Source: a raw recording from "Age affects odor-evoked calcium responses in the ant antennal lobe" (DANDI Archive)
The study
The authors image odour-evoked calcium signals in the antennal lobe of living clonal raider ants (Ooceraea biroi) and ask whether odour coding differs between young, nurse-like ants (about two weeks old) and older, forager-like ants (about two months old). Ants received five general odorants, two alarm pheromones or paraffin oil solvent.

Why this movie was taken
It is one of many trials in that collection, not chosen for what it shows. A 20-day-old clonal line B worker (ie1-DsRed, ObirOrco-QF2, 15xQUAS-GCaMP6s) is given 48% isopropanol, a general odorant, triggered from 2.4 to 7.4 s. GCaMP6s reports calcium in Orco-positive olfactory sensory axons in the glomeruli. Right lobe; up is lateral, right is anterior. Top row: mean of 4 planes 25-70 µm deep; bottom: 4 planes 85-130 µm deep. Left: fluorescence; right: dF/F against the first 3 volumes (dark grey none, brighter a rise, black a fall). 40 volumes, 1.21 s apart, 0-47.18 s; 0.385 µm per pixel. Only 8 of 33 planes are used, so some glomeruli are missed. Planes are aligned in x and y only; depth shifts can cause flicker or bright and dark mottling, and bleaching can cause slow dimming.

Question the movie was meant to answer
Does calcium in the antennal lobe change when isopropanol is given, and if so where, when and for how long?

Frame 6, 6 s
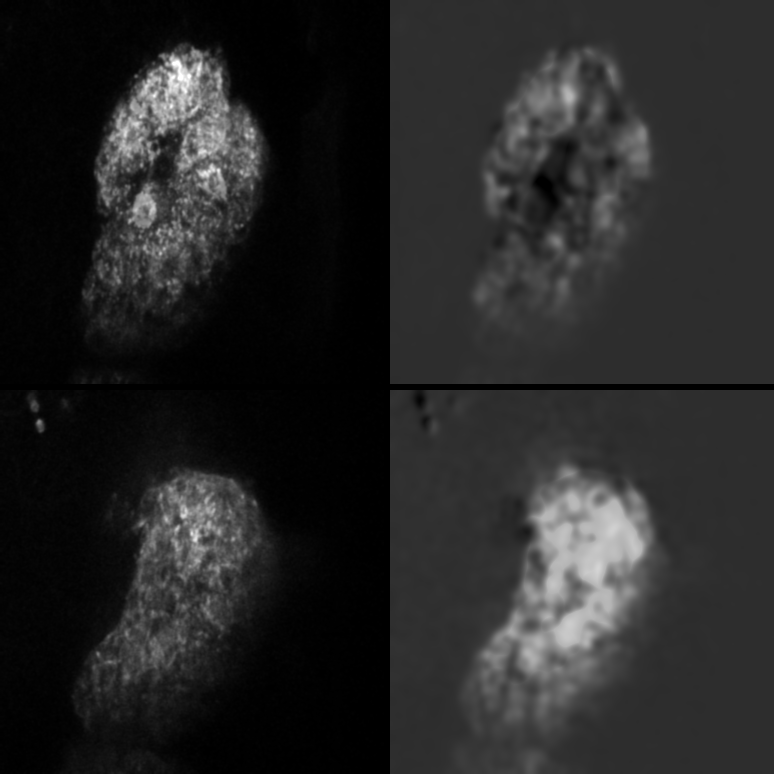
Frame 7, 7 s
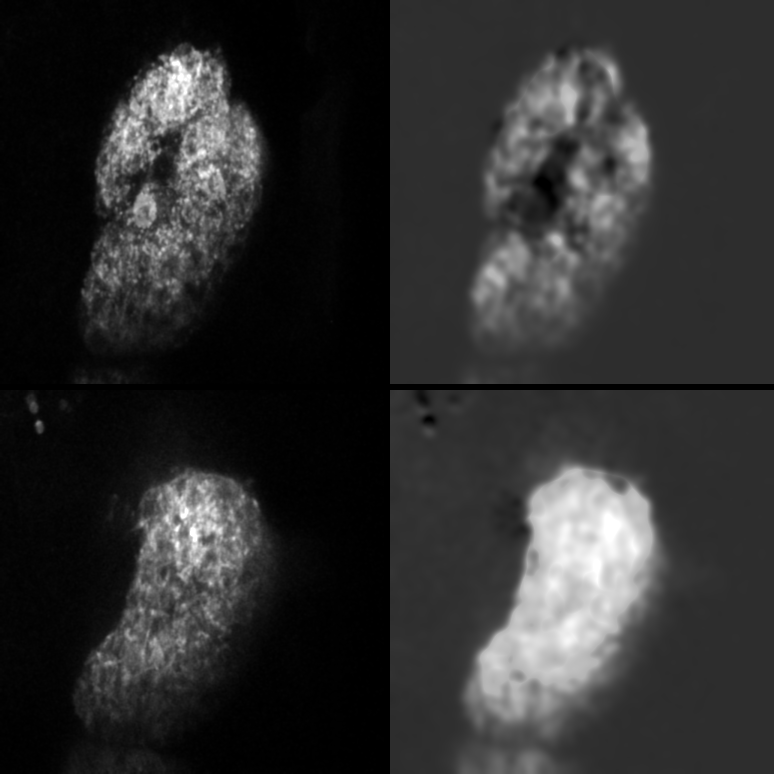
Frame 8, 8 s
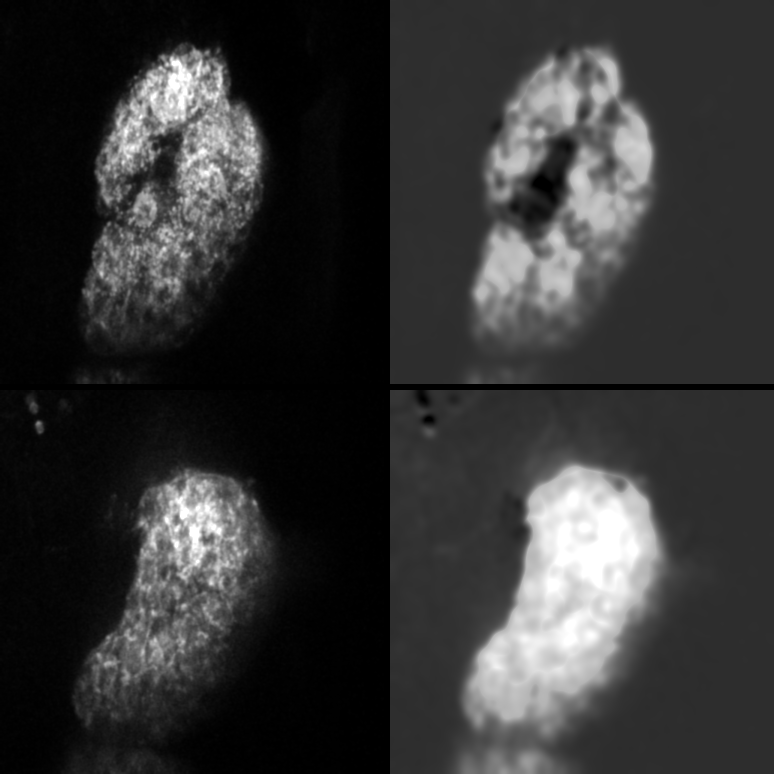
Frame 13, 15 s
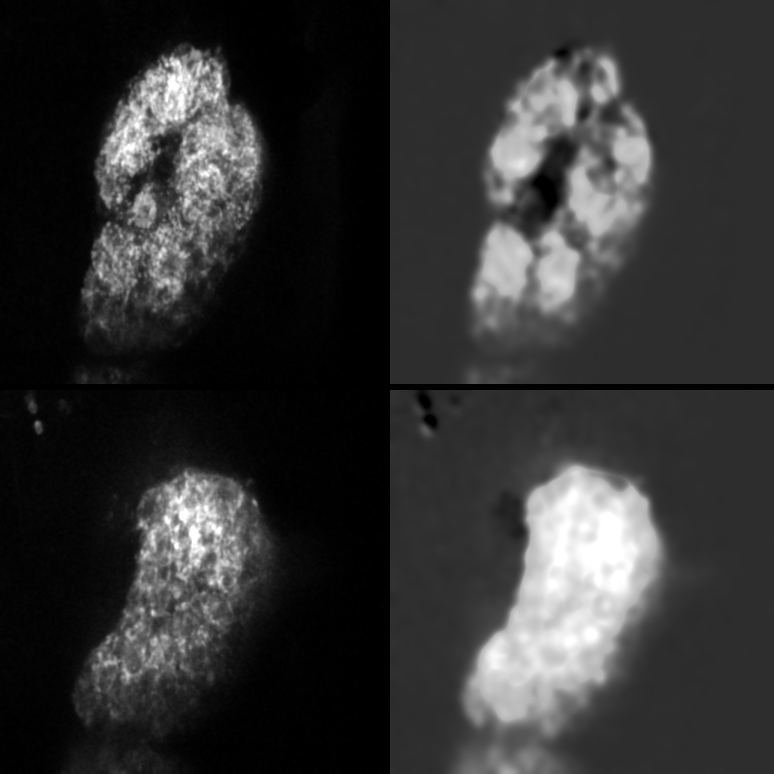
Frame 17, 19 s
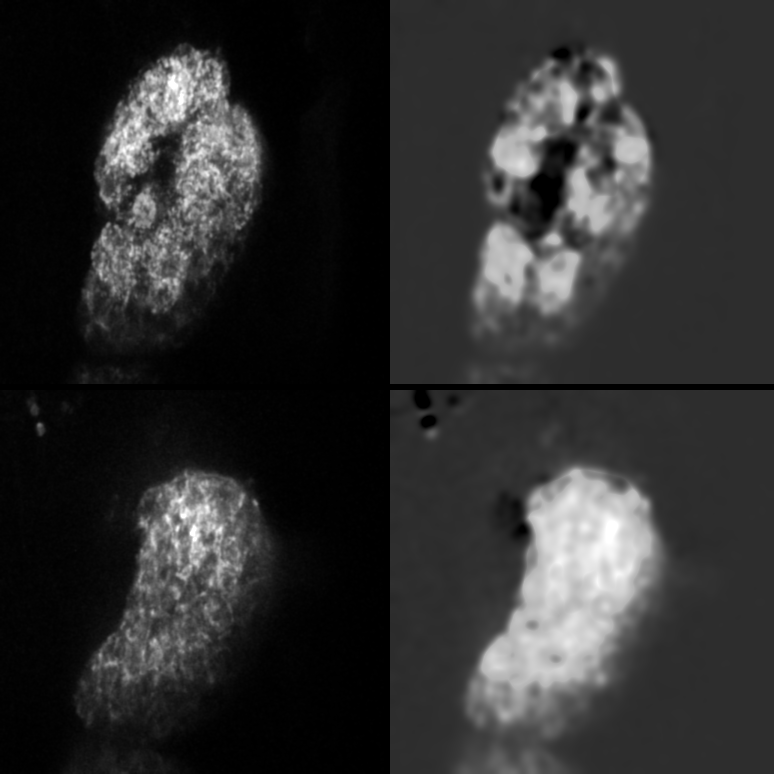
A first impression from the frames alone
A general odorant raises calcium across nearly the whole deep lobe instead of in a few glomeruli. Seen: deep dF/F goes from mixed mottling at 5 s to a patchy rise at 6 s and an almost continuous rise by 7-8 s, then breaks into patches again as it falls. Known: combinatorial coding usually recruits a subset of glomeruli, but high concentrations broaden recruitment. Inference: 48% isopropanol may drive many receptors weakly, or an alcohol this concentrated may act on sensory neurons or terminals independently of receptor tuning. Out-of-focus light and a dim baseline could also merge separate active glomeruli into one field. The earlier notes report a broad deep rise to 3-hexanone in the same ant, so deep terminals may be generally excitable or hard to resolve.

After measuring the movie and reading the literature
Strong isopropanol broadly excites young ants' odour centre
A strong puff of isopropanol raised calcium in odour-sensing nerve endings across most of the imaged antennal lobe in two of three young ants and more patchily in the third, a broad response that the paper behind the recordings already reports.

The decisive tests of mechanism, namely solvent, dilution, single-plane counts and a calcium-insensitive marker, could not be run on the movies available. What can be said is that sensory axon terminals of this 20-day-old ant brightened over most of the imaged lobe after 48% isopropanol. The deep median is flat at 4.8 s and reaches dF/F 1.85 at 10.9 s, with 95% of the area above 0.2. All 32 core tiles of 10 µm reach a dF/F of at least 1.25, starting between 5.5 and 6.2 s. This is not special to depth: shallow planes gain the same absolute fluorescence from a brighter baseline.

The response is near lobe-wide in three isopropanol trials from two ants. The third ant is patchy, with 21 of 36 tiles above 0.5, and its movie is dim and has a motion jump. 3-hexanone gave a larger broad rise in the first ant (40 of 40 tiles). An older ant given propionic acid showed only a late focal spot, but it differs in both age and odour.

Averaging four planes partly creates the continuous look. In a simple simulation, half of the glomeruli being active already fills 96-100% of the map. Only 5-10% active gives maps far more uneven than the one seen (CV 0.77 or more against 0.35), so recruitment of only a few glomeruli is unlikely; roughly half or more is a model-dependent estimate. Light from shallow tissue adds nothing detectable just outside the deep lobe. An earlier notch test was selected by its outcome; the unselected version gives a 5% rise, still tiny. Slow depth drift is real and may explain late mottling.

The likeliest cause is strong vapour recruiting many types of sensory neuron in young ants. That is inferred. A direct alcohol effect is disfavoured because a ketone acts alike and because the paper reports countable responses to ethanol and a more than 57-fold loss of isopropanol responses with age. Coupling between neurons remains open: tile onsets are close together in the main ant but spread over 3.9-10 s in the 18-day ant.

The finding is already in print. The source paper states that 48% 3-hexanone and isopropanol 'frequently generated very broad responses across large portions of the AL in young but not old ants', citing Figure S3A, and that this breadth prevented glomerulus counts. The figure could not be viewed. Nothing biological is left as new.

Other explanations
1. Blur plus four-plane averaging filling gaps between active glomeruli: certainly contributes to the continuous look; about 5% as the sole account with only a few glomeruli active. For: simulations show 12 µm glomeruli, 10% active, 6 µm blur reach 96% coverage; glow extends past the lobe (70 units at 0-10 px outside). Against: such a map has CV 0.77 versus 0.35. Light from shallow planes: outside the deep lobe, dF is 44 units under the bright shallow lobe and 42 without it. An earlier notch value of -12% was picked because it fell; an unselected box gives +5% (5 units) under a shallow rise of 961 units, with +40% when lobe pixels in the box are included. These tests cover only places outside the deep lobe.
2. Non-receptor action of concentrated alcohol, or spread by coupling between neurons: about 15-20%. For: near-common time course, alike coarse maps for two odorants. Against non-receptor alcohol action: 3-hexanone, a ketone, does the same in this ant; the paper counts discrete responding regions for 48% ethanol and finds a >57-fold fall for isopropanol with age.
3. Depth shift: under 3% for the rise. Drift is real (upper-left cells lose up to 57%; texture correlation 0.65 at the end) and can explain late mottling.
4. Dim-baseline inflation: explains the deep/shallow dF/F difference, not the rise.
5. pH or other calcium-independent GCaMP change: about 5%, untested.
6. A generally excitable preparation: untested in this ant; the paper reports sparse alarm pheromone responses in young ants at 48%.

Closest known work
PMC11265976 (opened): same dataset, odour, dose, age group and phenomenon. Left over here are only small technical additions: tile timing, the deep/shallow baseline point, and a rough model of how plane averaging inflates coverage.
PMC2841603 (opened at passages): Camponotus ant, output neurons, 11 aliphatic odours evoke particular glomerular clusters; different cells, species and odours, and patterned activity.
PMC6157317 and PMC9940637 (not opened, abstracts only): many neurons share one ant sensillum; background for coupling only.
PMC13733831 (record searched, no matching passage): spontaneous activity in development, not odour responses.
Hart et al. 2023, reference 18 of the source, was not found.

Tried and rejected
Saturation: at most 1.4% of lobe pixels in sampled frames. Light from shallow planes: no excess outside the deep lobe. Global gain change: right-hand background stays at 3-4 units and upper-left cells fall. Motion: no texture jump at onset in the main movie; the same measure catches the real jump in rec_16036804 (correlation near 0 at frame 7). Only a few active glomeruli plus averaging: too uneven in simulation. Rise limited to deep planes: rejected. Odour-specific fine map: not resolvable. Selected notch test from a check: replaced by an unselected box. Contrast case: the tile measure does not return 'broad' for propionic acid in an older ant.

